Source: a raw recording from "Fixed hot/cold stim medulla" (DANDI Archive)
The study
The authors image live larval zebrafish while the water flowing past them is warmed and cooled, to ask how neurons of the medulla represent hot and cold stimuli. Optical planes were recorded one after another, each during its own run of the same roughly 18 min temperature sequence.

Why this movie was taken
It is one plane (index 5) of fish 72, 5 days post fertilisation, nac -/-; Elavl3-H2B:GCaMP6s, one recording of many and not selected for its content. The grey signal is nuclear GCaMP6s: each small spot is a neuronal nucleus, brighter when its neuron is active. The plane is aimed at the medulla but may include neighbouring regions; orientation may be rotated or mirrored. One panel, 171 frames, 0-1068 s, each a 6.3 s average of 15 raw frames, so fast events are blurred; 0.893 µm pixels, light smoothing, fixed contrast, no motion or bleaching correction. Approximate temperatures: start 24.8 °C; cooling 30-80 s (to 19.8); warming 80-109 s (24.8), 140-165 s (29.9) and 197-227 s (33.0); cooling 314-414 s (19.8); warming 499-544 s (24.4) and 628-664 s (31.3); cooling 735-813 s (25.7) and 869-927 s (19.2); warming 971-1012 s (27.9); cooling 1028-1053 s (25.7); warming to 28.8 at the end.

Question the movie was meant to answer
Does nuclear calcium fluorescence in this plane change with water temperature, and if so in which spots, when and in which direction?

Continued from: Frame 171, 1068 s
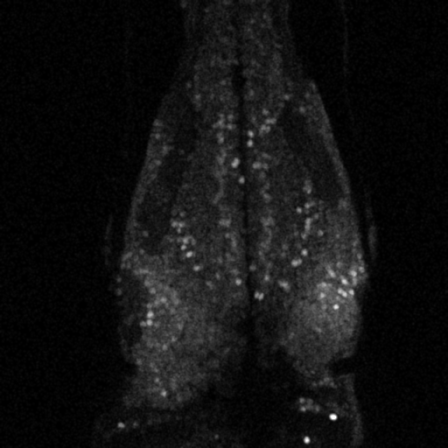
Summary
Hindbrain neurons turn temperature into spatially selective activity, probably using input from trigeminal and other sensory neurons outside this view. Dense lateral clusters near the probable cerebellum gained nuclear calcium during three deep coolings (38-75, 346-415 and 869-936 s) and modestly during the milder one (735-813 s). They declined slowly in steady cold and quickly with rewarming after 80, 499 and 971 s. Cold level accounts for most of their signal, with a smaller boost from cooling itself and slow adaptation.

Neurons along the medial neuropil border joined near 22-21 °C in all three deep coolings (63-75, 396-415 and 898-924 s), then faded sooner than the clusters. Border chains also lit up in strong heat (214-232 and 660-672 s), but these were mostly other nuclei. A pair of nuclei at the outer cluster edge fired briefly during several warmings. Paramedian neurons favoured cold but also brightened at nearly steady temperature. Short bursts, most with signs of movement, came at 6, 314, 534-540, 754 and 993 s.

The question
Largely answered for groups of nuclei, not for single-cell tuning. Fluorescence does change with temperature. The lateral clusters rise with cooling and fall with warming: compare 383-415 with 528 s, and 898-936 with 980-986 s. Border nuclei form a repeatable cold set and a repeatable heat set. The outer-edge pair rises with warming (about 151, 634-647 and 993-999 s, one of them also at 207 s) and falls before the heat ends, so it follows warming rather than heat.

The main limit is drift locked to temperature. The brain moves about 9 µm along its axis and 3.5 µm sideways, and this displacement alone predicts the cluster signal about as well as temperature does. Depth probably changes too. Similar heat and cold responses in other planes of this larva and in other larvae make real activity the better explanation, but individual gains and losses stay uncertain.

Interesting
1. Heat and cold recruit intermixed but mostly separate border neurons. About half of the brightest nuclei recur between the two heat episodes or between the deep coolings, but only 2-8% coincide between heat and cold, no more than chance. Two other planes show the same separation; another larva showed more overlap. Drift could inflate the difference. Volumetric imaging with motion correction and tail recording would test it and separate sensory from swim drive.

2. The clusters carry some history. At about 25 °C they were more active after cooling (848-862 s) than after rewarming (584-622 s), by about 15% on one side and 7% on the other. This suggests partial coding relative to recent temperature, but the difference is small and drift adds to it. Steps to one temperature from different baselines would test it.

3. Rapid rewarming from deep cold evoked broad bursts near 24 °C (534-540, 993 s), with half of the brightest nuclei shared. Bursts at similar phases in another plane of this larva, and in another larva for the first rewarming, make coincidence unlikely. No behaviour was recorded, so whether warming drives the neurons directly or through swimming is unknown. Tail tracking with paralysed controls would decide.

